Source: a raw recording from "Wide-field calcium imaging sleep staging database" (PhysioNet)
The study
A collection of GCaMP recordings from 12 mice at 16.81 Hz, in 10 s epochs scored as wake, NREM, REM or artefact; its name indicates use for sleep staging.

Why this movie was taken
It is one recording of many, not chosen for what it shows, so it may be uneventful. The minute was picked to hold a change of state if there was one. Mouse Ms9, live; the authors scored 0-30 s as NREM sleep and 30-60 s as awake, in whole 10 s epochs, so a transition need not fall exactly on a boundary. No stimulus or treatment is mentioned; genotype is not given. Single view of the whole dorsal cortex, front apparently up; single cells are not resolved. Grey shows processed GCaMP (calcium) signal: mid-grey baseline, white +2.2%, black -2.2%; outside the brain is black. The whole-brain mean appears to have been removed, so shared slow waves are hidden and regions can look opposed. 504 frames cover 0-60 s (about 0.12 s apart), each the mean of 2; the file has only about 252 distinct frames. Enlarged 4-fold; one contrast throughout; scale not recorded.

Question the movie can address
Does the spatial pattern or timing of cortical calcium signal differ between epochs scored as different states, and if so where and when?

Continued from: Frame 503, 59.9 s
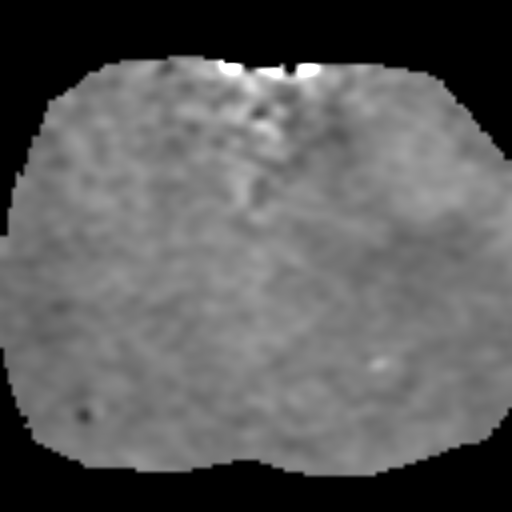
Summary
The cortex of this living mouse works as linked regional networks. Callosal and thalamic connections can pair the hemispheres, while sleep-wake neuromodulators set how strongly neurons alternate between up and down states. GCaMP reports the pooled calcium activity, presumably neuronal.

During scored NREM, anterior cortex repeatedly led and then fell as central or more posterior cortex became relatively active (0.7-1.2, 3.6-4.8, 9.5-10.5, 13.7-15.3 and, most clearly, 15.7-17.6 s). Over these 30 s, anterior signal leads central signal by about 0.8 s (correlation 0.54, above chance), passing through the areas between. Somatosensory areas also dipped in both hemispheres (8.3-9.0 and 11.1-11.7 s). These events probably reflect slow waves. The strongest front-to-back contrast came abruptly at 32.2 s, after the scored boundary. The medial frontal signal then stayed high to about 36 s, and the right posterior spot jumped from dark to bright at 34.2 s. Bilateral anterior leads still followed in scored waking (40.3, 46.1 and 53.7 s), two of them handing over to the centre (48.0-48.9 and 53.7-54.5 s), besides a brief rise in right motor cortex at 56.8 s, gone by 57.0 s. The frontal midline flickered throughout, probably from sinus or movement effects.

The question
This movie answers the question only partly, and leans towards a difference of degree. No pattern switches at 30 s and lasts. Front-then-centre passages occur in both states. They are more regular in scored NREM: the lagged correlation is 0.54 before 30 s, 0.35 after it, and 0.22, no better than chance, from 37 s. Slow regional fluctuation (0.3-1 Hz) is also about 30% weaker after 30 s, but epochs of other recordings do not separate by state in this way, so it is no marker. The cluster at 32-36 s may be the real arousal, two seconds or more after the scored boundary; movement and falling blood volume could explain much of it. Paired dark margins at 41.5-46 s may also suggest movement, but brief bright margins occurred in NREM (12.6 s). Mean removal may hide the global slow waves that best separate these states, and there is one transition in one mouse.

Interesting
First, anterior cortex repeatedly hands its lead to central, then lateral and posterior cortex over about 1 s. Intermediate positions and a lag beyond chance favour a preferred slow-wave path over a standing pattern changing sign. A lag of about 1 s recurs in two other recordings of this mouse and one of another. I am fairly sure of the order, moderately of travel. Lag maps before mean removal, with EEG or local field potentials, would test it.

Second, anterior signals fluctuate about twice as much on the right as on the left, yet the two motor areas rise and fall together without delay (correlation 0.74 in NREM, 0.64 in waking). The apparent right-sided lead may thus be largely a stronger copy of a bilateral pattern, through excitability, optics or blood volume. Confidence is moderate; other sessions and mice, haemodynamic correction and a calcium-insensitive fluorophore would help.

Third, the sagittal sinus and its tributaries went dark together at 0-0.8 and 44.2-44.4 s while cortex beside them was high. Vessels hold little GCaMP, so they may betray a shared cortical rise that mean removal hides; movement or blood volume could do the same. Confidence is low to moderate, and the signal before mean removal would settle it.

Fourth, the right posterior spot stepped to bright within about 0.2 s at 34.2 s, darkened over 44.3-46.3 s and brightened again by about 54 s. The step favours a tissue shift; the slower changes could be vessel calibre. I am fairly sure it is not neuronal, unsure of its link to arousal; reflectance imaging with pupil and movement records would test it.

